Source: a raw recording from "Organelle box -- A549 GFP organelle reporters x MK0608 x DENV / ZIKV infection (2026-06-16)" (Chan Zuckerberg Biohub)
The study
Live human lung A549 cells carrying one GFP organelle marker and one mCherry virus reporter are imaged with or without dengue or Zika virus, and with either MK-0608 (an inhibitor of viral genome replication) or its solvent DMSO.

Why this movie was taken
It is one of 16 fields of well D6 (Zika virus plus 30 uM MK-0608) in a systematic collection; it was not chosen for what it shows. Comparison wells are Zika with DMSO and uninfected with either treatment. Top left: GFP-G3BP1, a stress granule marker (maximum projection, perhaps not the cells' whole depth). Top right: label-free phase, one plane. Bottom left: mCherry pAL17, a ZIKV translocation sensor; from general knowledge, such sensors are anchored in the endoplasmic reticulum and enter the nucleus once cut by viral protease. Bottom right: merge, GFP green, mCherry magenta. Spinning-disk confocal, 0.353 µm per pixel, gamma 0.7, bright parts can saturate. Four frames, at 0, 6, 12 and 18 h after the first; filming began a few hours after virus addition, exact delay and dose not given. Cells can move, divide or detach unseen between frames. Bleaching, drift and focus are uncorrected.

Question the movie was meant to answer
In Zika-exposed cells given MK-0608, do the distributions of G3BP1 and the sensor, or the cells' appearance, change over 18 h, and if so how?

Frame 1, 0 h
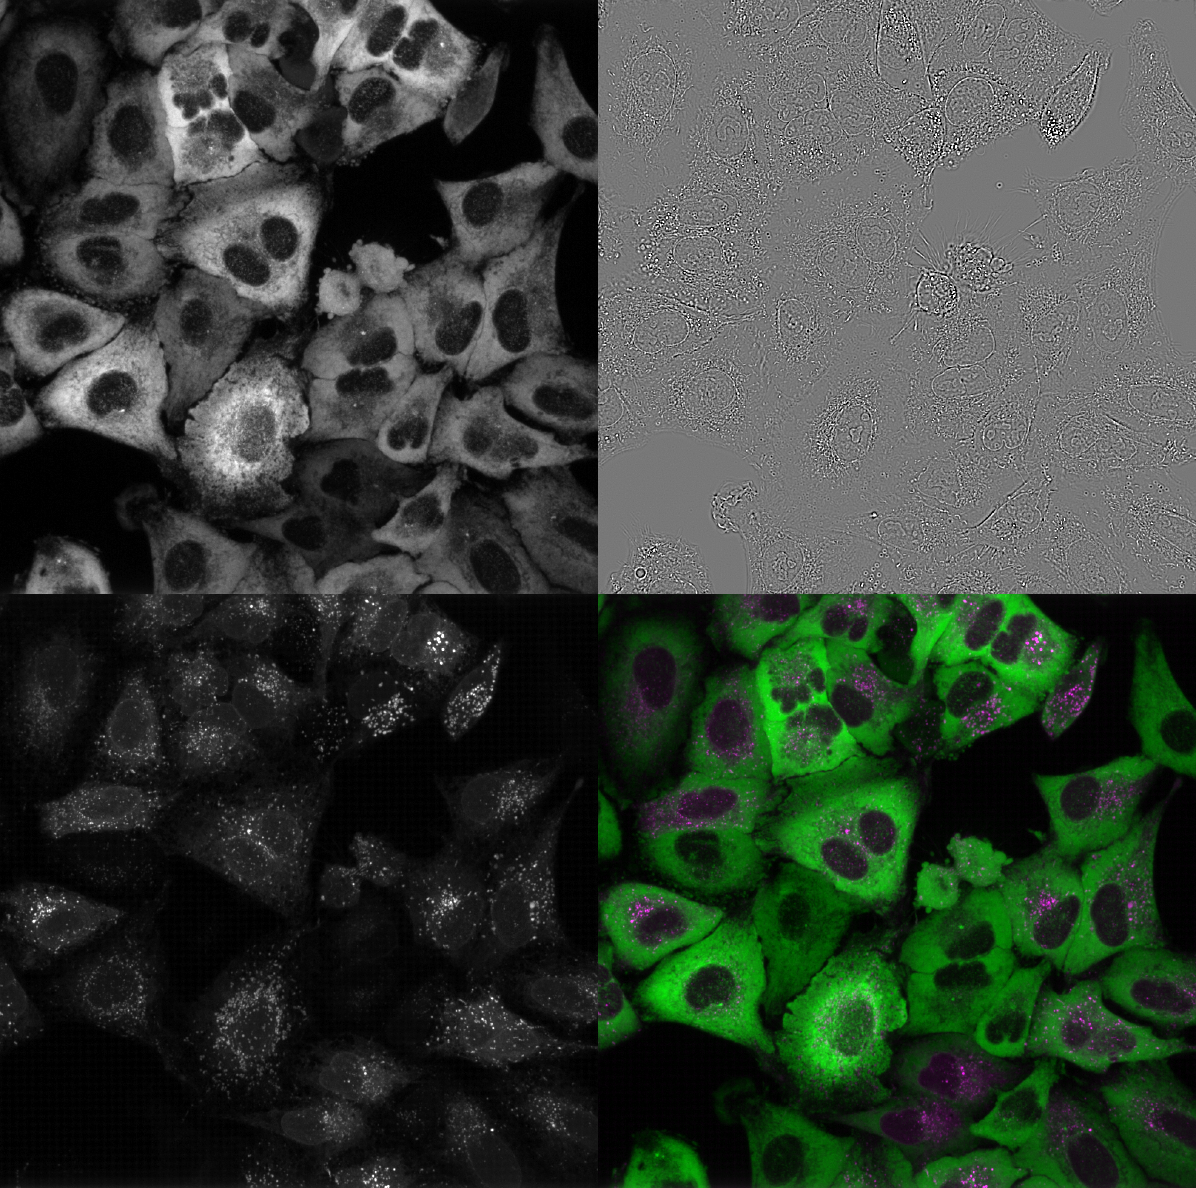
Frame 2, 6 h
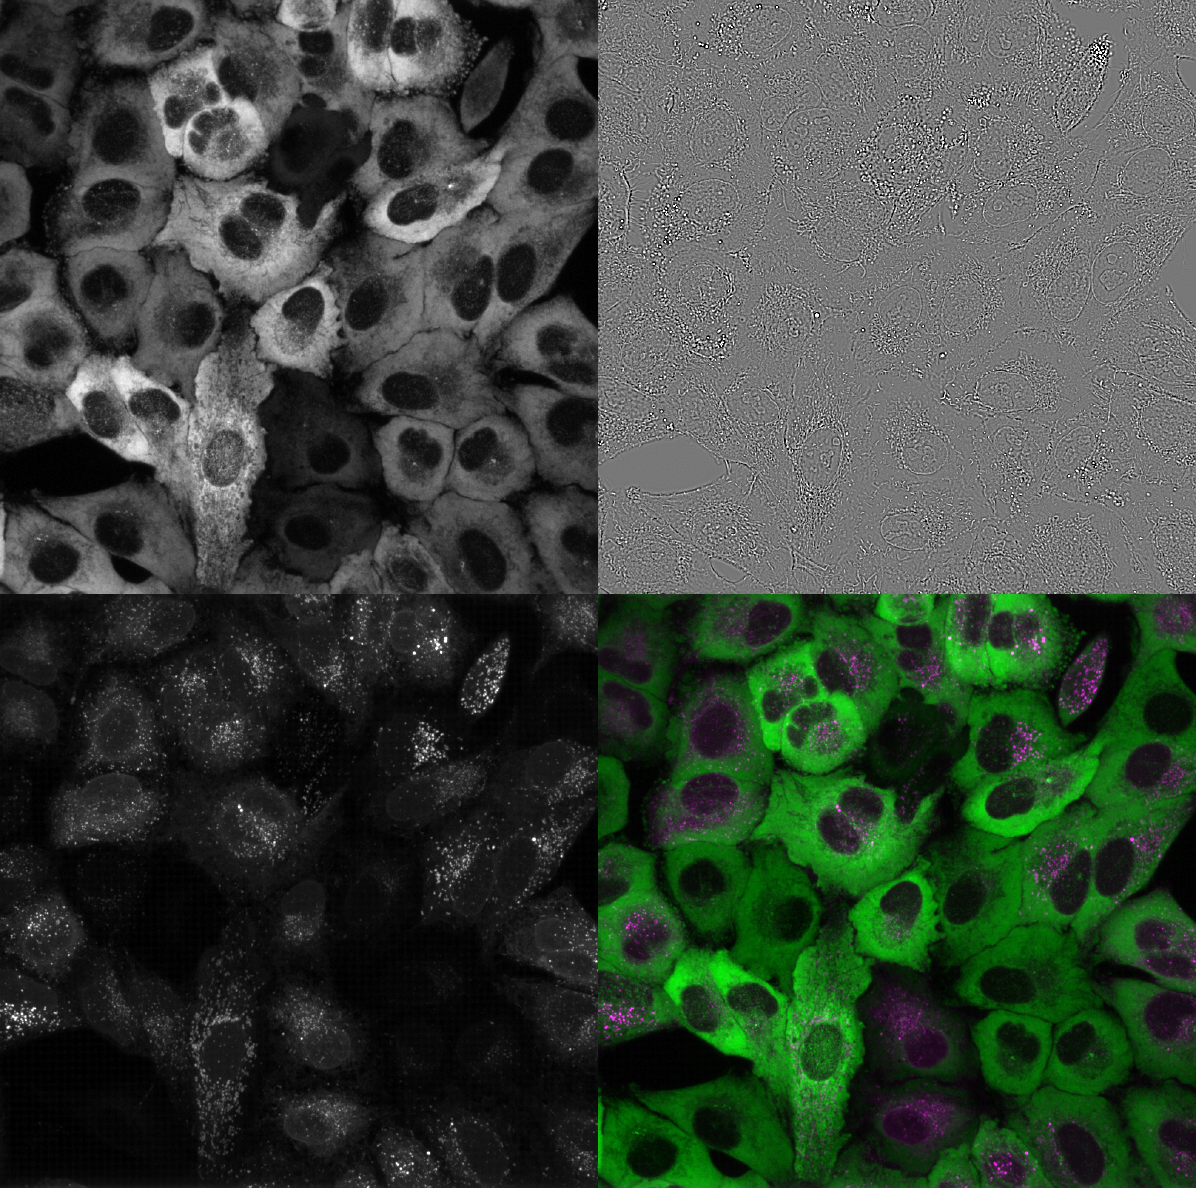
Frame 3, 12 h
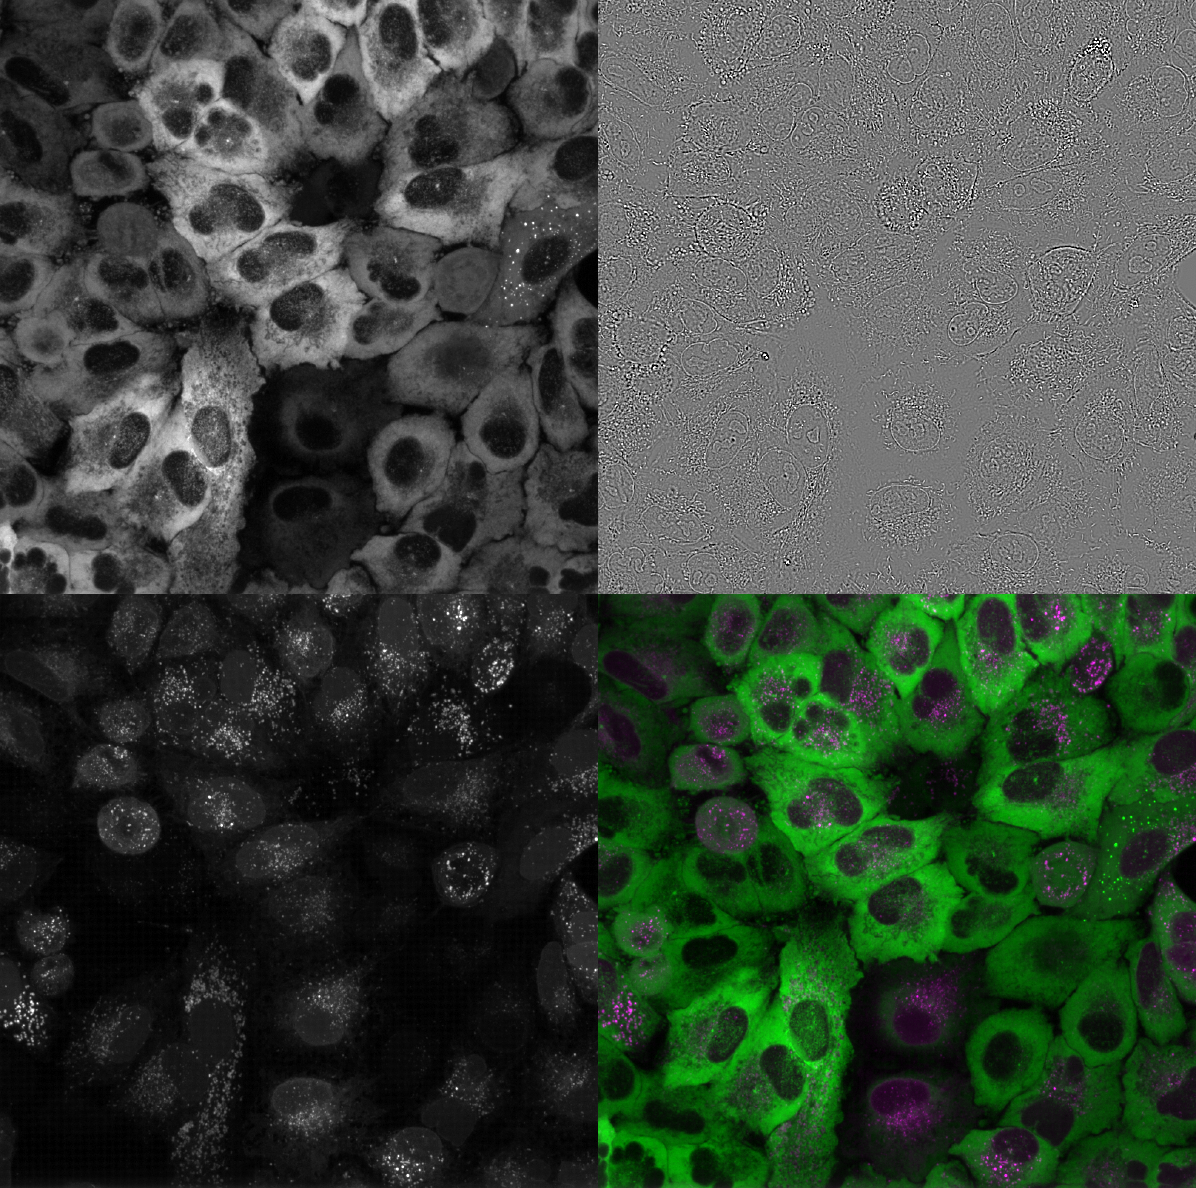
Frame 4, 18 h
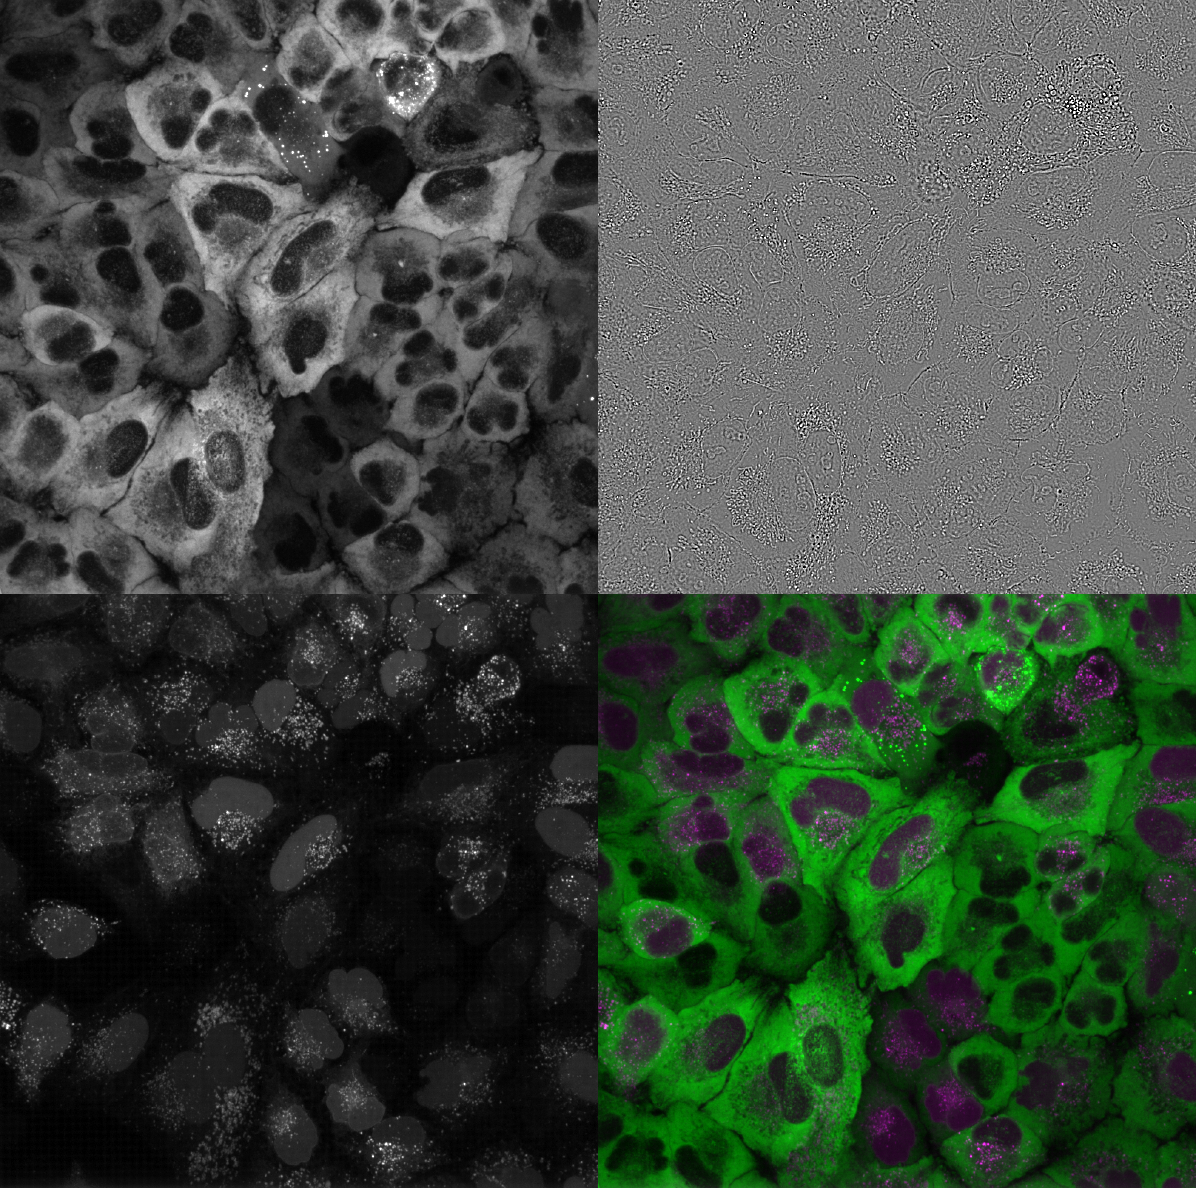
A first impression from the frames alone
Stress-granule-like G3BP1 foci appear in single cells under MK-0608, always with a sensor-filled nucleus. Seen: one cell at 12 h and two at 18 h carry many discrete G3BP1 foci, while adjoining cells keep G3BP1 diffuse. Per the notes, each has a sensor-filled nucleus, uninfected fields have no such cells, and Zika with DMSO has many. Known: flaviviruses often suppress granules, and PKR can sense viral RNA. Inference: with genome copying restricted, a few cells may pass the sensing threshold while too little viral protein or RNA has accumulated to block granule assembly. Most sensor-filled cells have no foci, so cleavage alone does not predict granules. Chance overlap is possible with only three cells.

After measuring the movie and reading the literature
Some drug-treated Zika-exposed cells form G3BP1 granules
In Zika-exposed cells given the antiviral MK-0608, 10 clear cells in three fields had small clumps of the protein G3BP1 at 18 h, all 10 with the viral-protease sensor visible in the nucleus; one untreated infected field had many more, and earlier, so these may be cells in which infection got past the drug.

What could not be tested comes first. Nothing here shows viral RNA, PKR or RNase L activity, so the cause of the foci is untested. Nor is it shown that granule cells are enriched for nuclear sensor over their neighbours: the two groups were measured with different rings, and scoring was not blind.

Seen: in this Zika-exposed, MK-0608-treated field, G3BP1 is smooth in almost every cell, but one cell at 12 h and two at 18 h carry many sharp foci. They do not coincide with the sensor puncta. Maximum projection may merge foci or stack overlapping cells, but it treats every well alike.

Two more fields of the well show eight such cells at 18 h. All 10 of 10 clear 18 h granule cells have a filled-looking nucleus (ratio 2.4-7.1; uninfected 97.5th percentile 2.2). Against this, the 12 h cell reaches only 2.1, two of the 10 have nuclear signal below usual uninfected levels, and 28 of 73 nuclei in these fields pass the threshold anyway. "Always with a sensor-filled nucleus" therefore holds for 10 of 10 at 18 h and is borderline at 12 h. Many filled nuclei have no foci. No such cell was seen in two uninfected fields, one with drug.

The first reader's mechanism is not supported. If weak replication freed granules from viral blockade, one would expect them to be commoner under drug. By the same detector at 18 h, 12 of 166 regions in three drug fields carry 8 or more foci, against 30 of 55 in one vehicle field and 0 of 112 in uninfected fields. At 12 h the vehicle field has 27 of 66. The detector misfires at other times (up to 4 of 53 regions uninfected) and does not separate D6_0 from its own earlier frames, so the drug-field count rests on the eye. With one vehicle field, field or well differences remain possible. The best reading, inferred at about 70%, is infection delayed or escaped from the drug. By eye, D6_11 cells went from diffuse G3BP1 and weak nuclear sensor to foci and filled nuclei within one 6 h gap; this was not measured, and some of these cells had divided.

"Stress granule" is unproven. Wild-type A549 given poly(I:C) form small RNase L-dependent bodies containing G3BP1 (PMC7008361); foci here, mostly about 0.55-0.85 um, lie near the sampling limit.

The nearest paper opened, PMC10830107, reports stress granules in 10% of Zika-infected A549 cells. What is left is a modest extension: similar cells under MK-0608, seen live beside a protease sensor. I found no report of that pairing. Decisive tests: RNase L and PKR knockouts, PABPC1, TIA1 and dsRNA staining, frequent imaging, and blind scoring across all fields.

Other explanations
1. Foci are RNase L-dependent bodies (RLBs), not stress granules: about 50%, compatible with the best explanation. For: wild-type A549 made only RLBs after poly(I:C), and RLBs are small, spherical and G3BP1-positive (PMC7008361); foci here are small. Against: size is near the sampling limit, no marker; p-eIF2a-positive stress granules are reported in Zika-infected A549 (PMC10830107).
2. Weak replication lets granules escape viral blockade (first reader): about 8%. For: it allows for granules in a minority. Against: 12 of 166 regions under drug versus 30 of 55 with vehicle; drug did not raise their frequency in the fields read. A blockade effect within single cells is not tested.
3. Sensor link is chance overlap, foci otherwise virus-related: about 15%. For: filled nuclei are common at 18 h, unequal rings, no blinding, borderline 12 h cell. Against: 10 of 10.
4. Drug toxicity or general stress: about 4%. Against: none in 1 of 1 uninfected field with drug.
5. Projection, display, bleed-through or dying cells: about 3%. Against: puncta of the two channels differ; most granule cells are flat. The small bright 18 h cell could be dying.

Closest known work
Nearest: PMC10830107 (passages opened): A549 infected with Zika; 10% of infected cells contained SGs at 24 h, nearly all p-eIF2a positive. Same: cell line, virus, foci in a subset of infected cells. Differs: fixed, no MK-0608, no live protease sensor; the RNase L genotype for that figure is not settled by the passages read. Left as new: only that such cells also occur under MK-0608 and show the sensor in the nucleus.
PMC6613768 (passages opened): Huh7, about 10% of Zika-infected cells with TIA-1 foci, 1-25% by marker. Differs: cell type, fixed, no drug.
PMC7008361 (passages opened): wild-type A549 form small G3BP1-positive RLBs after poly(I:C). Differs: no virus.
PMC8177694 (passages opened): RNase L response varies between cells. Differs: dengue and influenza, mRNA export.
PMC9640912 (passages opened): ER-anchored flavivirus protease reporter enters the nucleus from about 8 h of dengue infection. Same kind of sensor; no G3BP1 or drug in the passages returned.
PMC5531678 (abstract opening only): Zika impairs SG assembly under oxidative stress.

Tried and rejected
Field-wide spot counts: background specks dominate; D6 hardly separates from controls. Automatic assignment to nuclei: separates C6_13 well, D6_11 moderately, D6_4 weakly, D6_0 not. So D6 granule cells were picked by eye. A chance calculation (0.38 to the 10th) was withdrawn because ring widths differ and cells are not independent. Two dim nuclei (D6_11 at 492,440; D6_0 at 545,370) were suspected sensor-negative; ratios are 3.1 and 4.1 but absolute signal is low. Fate of the 12 h cell: not recoverable. Not run: equal-ring measurement of all cells, blind scoring, formal tracking. Not opened: D6_12, C6_6, A6_1, B6_3.

